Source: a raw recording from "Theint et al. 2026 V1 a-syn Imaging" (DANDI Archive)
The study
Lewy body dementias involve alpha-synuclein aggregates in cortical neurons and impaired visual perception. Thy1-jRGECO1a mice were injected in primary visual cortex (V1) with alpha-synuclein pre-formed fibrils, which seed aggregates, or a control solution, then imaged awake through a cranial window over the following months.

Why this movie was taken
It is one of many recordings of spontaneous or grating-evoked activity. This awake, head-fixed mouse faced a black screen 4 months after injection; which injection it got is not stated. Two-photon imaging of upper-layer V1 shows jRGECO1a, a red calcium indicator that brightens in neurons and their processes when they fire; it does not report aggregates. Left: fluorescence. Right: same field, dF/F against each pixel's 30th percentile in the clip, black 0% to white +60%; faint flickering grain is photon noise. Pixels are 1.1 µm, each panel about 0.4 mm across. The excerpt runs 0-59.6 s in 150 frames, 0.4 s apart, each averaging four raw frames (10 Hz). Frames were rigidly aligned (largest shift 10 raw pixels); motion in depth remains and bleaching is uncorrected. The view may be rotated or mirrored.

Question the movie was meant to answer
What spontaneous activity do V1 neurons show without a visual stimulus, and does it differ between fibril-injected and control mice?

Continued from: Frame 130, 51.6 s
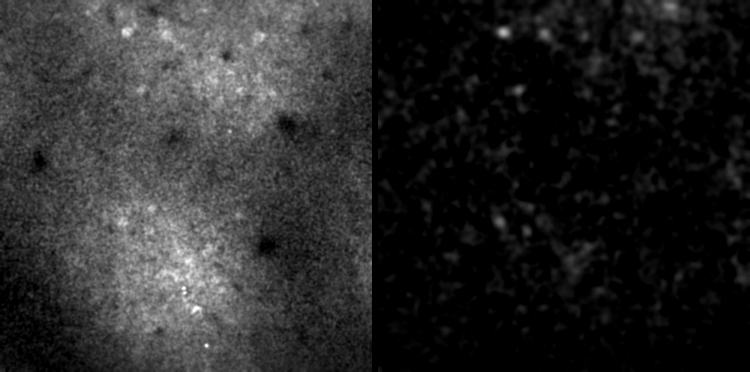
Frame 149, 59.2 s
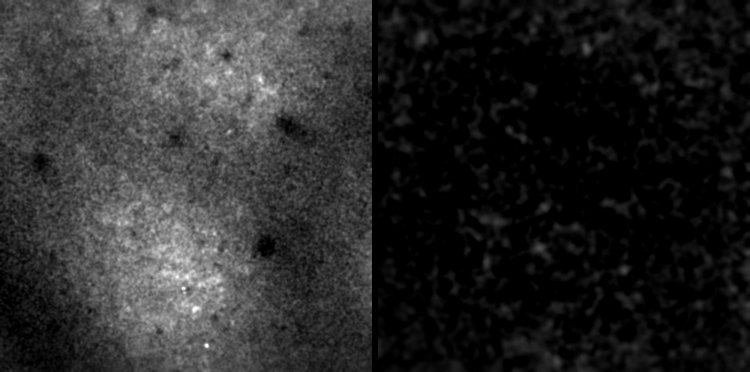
Shared excitatory drive returns as a series of separate short pulses. Neuropil signal rises at 52.8 s, mostly in the upper field (10% there, 4-5% elsewhere), is gone by 53.2 s, returns at 54.0-54.4 s over all but the lower right, and pulses again at 56.0 and 57.6-58.0 s, with near-silence between. Each pulse lasts under about a second. Because silence separates the first two, they are distinct episodes, not one rise spreading from the upper to the lower field.

A few cells join each one. A pair beside a vessel gap flares at 52.8 s and is gone by 53.2 s, a cell low in the lower patch peaks at 54.0 s and leaves a trace at 55.2 s, one left of the upper patch flares at 54.8 s, and one in mid-field at 57.6 s fades in place over 0.8 s. Such courses fit brief bursts with fast calcium clearance.

The long-firing upper-edge neuron is faint at 56.8 s and intense at 57.2-57.6 s at the same site, starting while the neuropil is still silent. It therefore fires in renewed bouts, partly independent of the shared drive. The fine texture shifts slightly around 58 s, so the last frames may lie at another depth. Whether this balance reflects seeded aggregates cannot be judged here.

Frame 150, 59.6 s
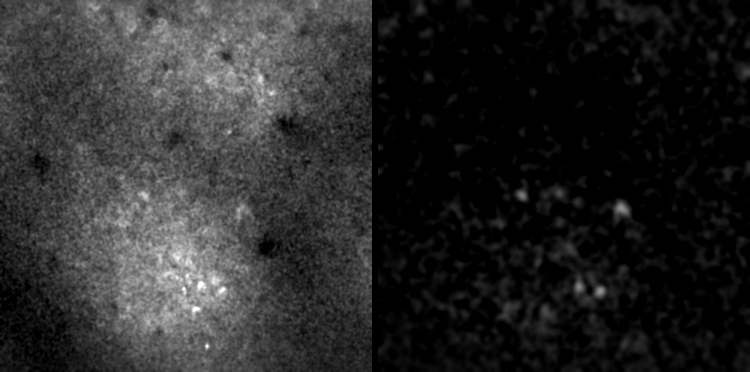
A small group of lower-field neurons probably starts firing as the clip ends, while the wider network stays quiet. Within 0.4 s four compact, roughly soma-sized spots brighten: a close pair in the lower patch, one at its upper margin, and one near the lower-right vessel gap, with a short extension that may be a dendrite. All four lie where cells were active earlier, among them the lower-patch cell of 48.8-49.2 s, so they are probably real neurons taking another turn. Neuropil rises only to about 4% in the lower field and stays near baseline above, so input shared by a few local cells, or excitation between them, fits better than a broad surge.

Displacement could still have brought them into focus together: the far-left gap and the gap beside the upper patch change shape in this frame, and the fine texture has been shifting since about 58 s. Their signals are also modest compared with the strongest cells of the minute. With no later frame to show decay in place, their firing now remains a probable reading.

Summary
Upper-layer V1 neurons excite one another, with inhibition limiting how many fire. Spikes admit calcium, which jRGECO1a reports until pumps and exchangers clear it, a half-decay of 0.1-0.2 s in Thy1-jRGECO1a V1 (PMC6181368). Over the minute the network probably alternated between near-silence and neuropil rises of about 10-30%, as fluctuating shared input to dendrites and axons could produce. One rise held from 4.8 to 12.0 s in the lower field and others for a few seconds (20.4-23.2, 26.4-27.6, 30-31, 34.8-37.2 s); later ones, near 40, 42, 51, 54, 56 and 58 s, were mostly shorter pulses. Soma-sized spots took turns, and more were active when neuropil was raised. Several sites fired repeatedly, above all an upper-edge neuron (14.0, 16.8-25.6, 46, 51 and 57 s) and an upper-patch neuron (1.2, 9.6-10.4, 28.4-30.8 s). Depth motion was real, clearest at 0.8-2.8 and 28.4-30.8 s with slower changes around 5-6 and 11-12 s. Most abrupt drops, including those at 20.0 and 24.4 s, left fixed bright specks undimmed and so probably reflect lost activity.

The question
Partly answered. Spontaneous activity combines sparse single-cell firing with a waxing and waning neuropil signal; the count of bright spots follows that signal, so cells are not simply asynchronous, although depth motion and neuropil light inflate some counts. The frames at 16.8-25.6 s support single-cell firing best, those at 19.6-24.4 s the broad pause, return and end. Three other recordings of this dataset with much smaller image shifts, one from this mouse, show similarly abrupt broad changes. Firing rates cannot be measured reliably, and slow bleaching lowers late values. Whether fibril-injected mice differ is not answered at all: this is one mouse of undisclosed treatment, without a known control. Without movement or pupil records, the role of arousal also stays a guess.

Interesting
1. The upper-edge neuron fired in bouts lasting from under a second to several seconds, sometimes while neuropil was silent (24.4-25.6 and 57.2 s). Selective input or intrinsic excitability could let single cells fire apart from their neighbours. Fairly sure of the firing, unsure of the cause. Targeted electrical recording during imaging would test it.

2. Neuropil rises favoured different regions: the lower field near 7.2 s, the upper at 18.0 and 52.8 s. Shared input may reach neighbouring cortex unevenly. Upper and lower fields rose together within the 0.4 s frame time, so nothing here shows activity travelling. Moderate confidence, since tilt could imitate part of it. Faster wide-field imaging with pupil and locomotion tracking would help.

3. One bright speck near the bottom of the field stays fixed and does not dim when neuropil falls, but loses up to half its brightness when the tissue shifts near 1 s and 30 s. It may be lysosomal indicator or lipofuscin, and it serves as a natural depth marker. Confident that calcium does not drive it, unsure what it is. Spectral imaging and later lysosome and phosphorylated alpha-synuclein staining would identify it.

